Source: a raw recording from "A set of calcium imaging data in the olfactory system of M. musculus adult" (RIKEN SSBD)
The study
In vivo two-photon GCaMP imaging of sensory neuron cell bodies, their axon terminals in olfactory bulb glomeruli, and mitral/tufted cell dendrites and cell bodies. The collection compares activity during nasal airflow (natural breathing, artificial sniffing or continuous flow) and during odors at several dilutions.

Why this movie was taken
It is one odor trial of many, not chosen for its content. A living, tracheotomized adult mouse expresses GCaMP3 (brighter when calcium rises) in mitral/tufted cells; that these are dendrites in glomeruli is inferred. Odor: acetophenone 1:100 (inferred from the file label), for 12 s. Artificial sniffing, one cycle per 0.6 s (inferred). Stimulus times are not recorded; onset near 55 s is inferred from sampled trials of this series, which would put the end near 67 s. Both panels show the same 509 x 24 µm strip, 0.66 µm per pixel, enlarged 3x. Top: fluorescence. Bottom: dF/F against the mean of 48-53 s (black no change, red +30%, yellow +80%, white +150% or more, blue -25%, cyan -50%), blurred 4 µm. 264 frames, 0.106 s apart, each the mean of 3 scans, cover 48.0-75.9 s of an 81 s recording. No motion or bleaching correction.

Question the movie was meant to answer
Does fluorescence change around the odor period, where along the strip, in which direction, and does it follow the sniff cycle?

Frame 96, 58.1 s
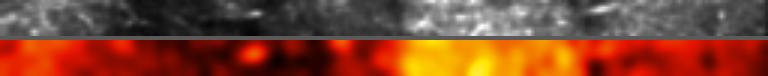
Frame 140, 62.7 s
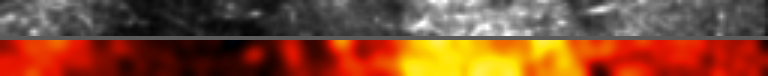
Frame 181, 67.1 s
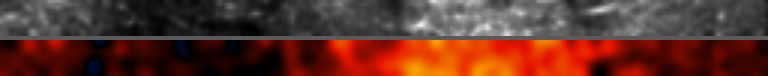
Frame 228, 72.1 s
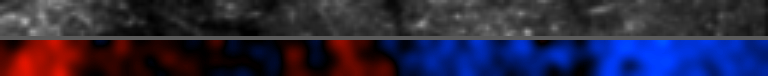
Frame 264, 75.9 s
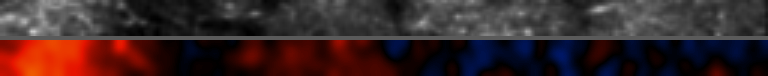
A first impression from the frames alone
Tufts excited by the same odor enter opposite after-states, divided at the seam, and the split does not follow response size. Seen: all four tufts rise during odor. After about 67.1 s the far tuft and central glomerulus keep pulsing above their means, while the seam and opposite-end tufts fall below theirs, with a sharp change at the seam (clear at 68.7, 69.4 and 71.0 s). The order is odd: the weakest-driven flanking tuft (opposite end, about 50% peak) undershoots most (about -23%), the strongest (seam, about 110%) undershoots 5-18%, and the far tuft (about 80%) does not undershoot. Inference: simple fatigue in proportion to drive does not predict this. Receptor-specific adaptation, lingering odor at some receptors, or local inhibition with its own spatial layout would fit better. The earlier notes say three repeat trials show the same after-states.

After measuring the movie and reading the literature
Same odor, different glomerular after-states
After the same 12-second odor excited four neighboring glomeruli in a mouse's smell center, two stayed raised and one fell clearly low in all four trials, while the most strongly excited one ended only slightly low; the cause is untested.

The test that would decide the cause, blank trials, is not available, nor are an odor sensor, sensory-terminal imaging or a z-stack. What follows is a confirmed observation with an open mechanism, from four tufts in one field of view.

Each glomerulus gathers input from one receptor type and passes it to mitral and tufted cell dendrites (cell type inferred). Acetophenone excites all four tufts for 12 s under artificial sniffing. Afterward they part. In the main movie they average +64, +47, +114 and +44% during odor, and +38, +24, -16 and -34% just after. Far and central stay raised and opposite-end falls in 4 of 4 trials. The seam tuft is less reliable: clearly low early in 2 of 4, slightly in one, not in one, though low in all by 73-76 s. The sharp sign change at the dark seam holds best in main and trial 6.

'Two after-states' is too simple. Central falls near 67.6 s, then rises to about 70 s; far does so more weakly. Opposite-end loses most of its sniff pulses and largely regains them; central gains pulses it barely had. The seam is best read as an ordinary border between glomeruli (inference).

After-level does not follow response size across tufts (r about 0), though it does within far and central. So fatigue in proportion to drive fails as a sole account, on four tufts. Projection is unlikely to create the split: signs are opposite in one frame, and averaging three scans acts equally everywhere. Strip excerpting hides the surroundings, and sizes depend on an uncertain black level. Pulses change out of proportion to brightness and gap structure is kept (r 0.92-0.98), against a whole-field focus change; structure in the responding tufts changed, so a local one is not excluded.

Lingering odor is a strong contributor to consider. The dip and rise is not simple washout, but a valve transient could shape it. I withdraw my phase argument against lingering odor: it depended on a clock fitted to the same tuft, and an independent clock removes it. Local inhibition is plausible and untested; glutamate imaging suggests suppression usually reflects reduced input.

The kind of event is known. The nearest paper opened reports glomerular OFF excitation and suppression in the same cell class, acetophenone included; another found ON-plus-OFF responses in 28 of 500 output measurements. What is left is a reproducible example under controlled sniffing. The source paper was not found, and its Figure 5 supplement may already plot these traces.

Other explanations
1. Lingering odor at some receptors, adaptation at others (50% as a main contributor). For: far and central keep enlarged sniff pulses, and central decays by 73-76 s. Against: both dip and then rise to about 70 s in 4 of 4, not simple washout; a valve transient over lingering odor could still give this. My earlier phase argument against lingering odor is withdrawn: far's return to its pre-odor sniff phase came from a clock fitted to far itself. The joint pre-odor frequency is 1.66625 Hz; even at 1.6675 Hz far stays 21-30 degrees from its pre-odor phase in 4 of 4.
2. Fatigue in proportion to drive (5% as sole cause): no scaling across tufts; only four tufts.
3. Local inhibition or its release (30% as a main contributor): fits opposite-end suppression and the central rise near 70 s; untested, and glutamate imaging usually ties suppression to reduced input. Overlaps rival 1.
4. Airflow change at valve closing (15% as sole cause): sniffing continues near 1.66-1.67 Hz, but flow was not recorded; blank trials would decide.
5. Focus or movement (7%): no z-stack. Against: shifts under 1 px, gap structure kept, pulses not proportional to brightness. A local focus change is not fully excluded.
6. Bleaching (under 2%): opposite signs, partial recovery, raw baseline similar in all trials.
7. Display, offset, averaging (under 2% for the signs).

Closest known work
NEAREST: PMC13066794 (opened; iScience 2026). Two-photon imaging of mitral/tufted dendrites in glomeruli of awake mice, acetophenone included; distinct ON and OFF populations, suppression of glomeruli after offset, and ON excitation followed by OFF activation or inhibition. Same phenomenon, cell class and odor. Differs: 5 s odor, awake; ON and OFF anticorrelated across many glomeruli, while my four tufts give r about 0 within one field, too few to contradict it. Left as new: an example under artificial sniffing, with pulse size followed after odor.
PMC8474650 (passages): ON plus OFF responses in 28/500 output measurements, off-activity then suppression in 2/500, complex types not seen in input. Differs: repeated short pulses.
PMC8059884 (passages): prolonged glutamate input to mitral/tufted dendrites after offset in some responses; suppression nearly always matches reduced glutamate. Favors an input origin.
PMC4219419 (passages): occasional mitral off-responses; none in almost 1000 external tufted cell-odor pairs.
PMC4585128 (passages): habituation after 30 s odor attributed to input; tests later pulses, not after-level.
PMC3610170, PMC5951802 (passages): habituation and sniff dependence; no such split in what I read.
Patterson 2013 and Matsumoto 2009: seen only in the reference list in a check, not read.

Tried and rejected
WITHDRAWN: return of far's sniff phase to pre-odor timing; an independent clock removes it. Odor-period pulses do peak earlier in far, 32-53 degrees at all clock values tried, 4 of 4. Two states, one per side of the seam: too simple. Uniform seam undershoot: 2 clear, 1 small, 1 absent early. Baseline pulse size as predictor of undershoot: far has the largest and rises. Focus test on z: gap structure argues against a whole-field change but a local one is not excluded. Detector offset: darkest displayed pixel bounds it at about 0.006 of the gray scale, and correcting leaves opposite-end at 0.62-0.71, but the display black level is unknown. Unlisted trial FOV2_7 could not be opened.

